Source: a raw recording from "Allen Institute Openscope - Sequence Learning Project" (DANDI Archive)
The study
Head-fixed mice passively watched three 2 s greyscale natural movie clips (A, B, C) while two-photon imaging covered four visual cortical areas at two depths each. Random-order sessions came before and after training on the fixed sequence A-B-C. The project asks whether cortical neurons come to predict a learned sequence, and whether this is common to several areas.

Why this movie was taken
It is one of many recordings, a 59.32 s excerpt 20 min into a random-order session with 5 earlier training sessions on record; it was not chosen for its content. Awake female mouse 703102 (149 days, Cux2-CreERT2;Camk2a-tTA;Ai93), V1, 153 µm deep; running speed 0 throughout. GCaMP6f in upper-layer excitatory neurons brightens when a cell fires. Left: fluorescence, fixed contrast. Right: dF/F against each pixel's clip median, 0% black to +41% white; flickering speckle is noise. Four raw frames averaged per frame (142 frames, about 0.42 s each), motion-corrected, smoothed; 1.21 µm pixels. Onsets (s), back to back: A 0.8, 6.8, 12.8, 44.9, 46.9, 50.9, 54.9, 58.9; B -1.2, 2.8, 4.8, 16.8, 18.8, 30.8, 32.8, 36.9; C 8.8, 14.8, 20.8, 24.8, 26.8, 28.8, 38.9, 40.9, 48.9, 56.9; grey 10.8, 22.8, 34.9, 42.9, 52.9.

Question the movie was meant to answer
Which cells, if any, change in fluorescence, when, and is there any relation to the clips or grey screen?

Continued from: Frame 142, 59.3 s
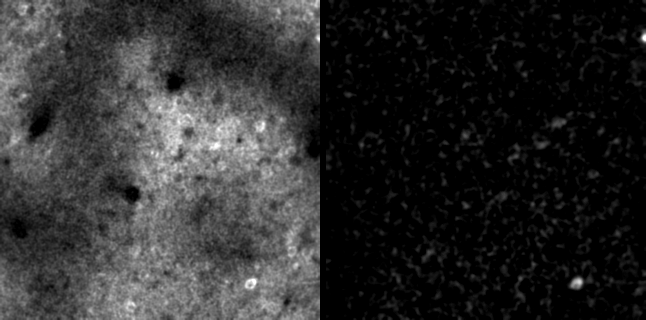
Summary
Layer 2/3 excitatory neurons of V1 fire sparsely. GCaMP6f reports each short burst as a brightening that usually fades within about a second, and different small groups take over as a clip proceeds. In A, a source at one lateral edge brightened 0.2-0.5 s into all eight showings (1.3 to 59.3 s), and one at the opposite edge in five. In B, a ring-shaped soma between vessels fired about 1 s into seven of eight showings, and the soma at the shaded band's margin fired strongly 1.3-1.8 s into six (0.4, 18.5, 20.2, 32.4, 34.5 and 38.3 s). In C, a corner source was active early in all ten, and a vessel-side soma fired late in nine (near 10, 16, 26, 28, 30, 40, 42, 50 and 58 s). Grey was mostly quiet, apart from three somata firing together at 12.2-13.0 s and one lower-edge soma at 43.8 s. Local visual features, carried by thalamic and recurrent input, probably drive the repeatable cells; other firing looks spontaneous. Such sparse, well-timed episodes are typical of mouse V1 during natural movies (PMC8397750).

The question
The movie answers it well for a few cells. Each clip has cells tied to a passage: the edge source to A's opening, the ring and margin somata to middle and late B, the corner and vessel-side cells to early and late C. None needs one particular preceding clip: the margin soma fired after B, C and grey, and the vessel-side soma after A, B, C and grey, favouring visual features over learned prediction. They are not perfectly reliable: the margin soma was silent in the B starting at 2.8 s and weak in the next, and the vessel-side soma missed the C at 20.8 s. A recording of the same field before any training shows what are probably the same somata already firing late in B and late in C, although that mouse was running, so these responses did not need the training. Grey gave no repeatable response. Quiet tissue may still fire single spikes, most of which such imaging misses (PMC8060029). Learned prediction remains untested here: A-B occurred once and B-C twice.

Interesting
First, the vessel-side soma's only failure came when C followed B, its trained predecessor, but the other B-C transition gave a full burst at 40.4 s. Consistent expectation suppression is therefore unlikely, with moderate confidence. A lower lateral soma fired 0.2 s into both Cs that followed B and into no other C; with two trials and firing in B as well, this is only a guess at a sequence effect. Many B-C and other transitions, before and after training, could test it.

Second, three separated somata fired together late in the first grey, but none of the four later grey screens repeated this. I am fairly confident it was not a regular grey response; a spontaneous network event or arousal shift is a guess. Pupil recordings and longer grey periods could test it.

Third, the background rose and fell by a few percent with the stimuli: it tended to rise about 1 s into B, and to fall in later A and early grey. Clip and time within it explain about a third of its variance, against about an eighth when clip labels are shuffled. It changed by a similar fraction across the field and the somatic rings did not sharpen in the dips, so visually driven neuropil is more likely than axial movement; in other work V1 neuropil responds reliably to visual stimuli and fluctuates coherently over 200 µm (PMC5519560). An activity-independent marker imaged alongside GCaMP6f would settle it.

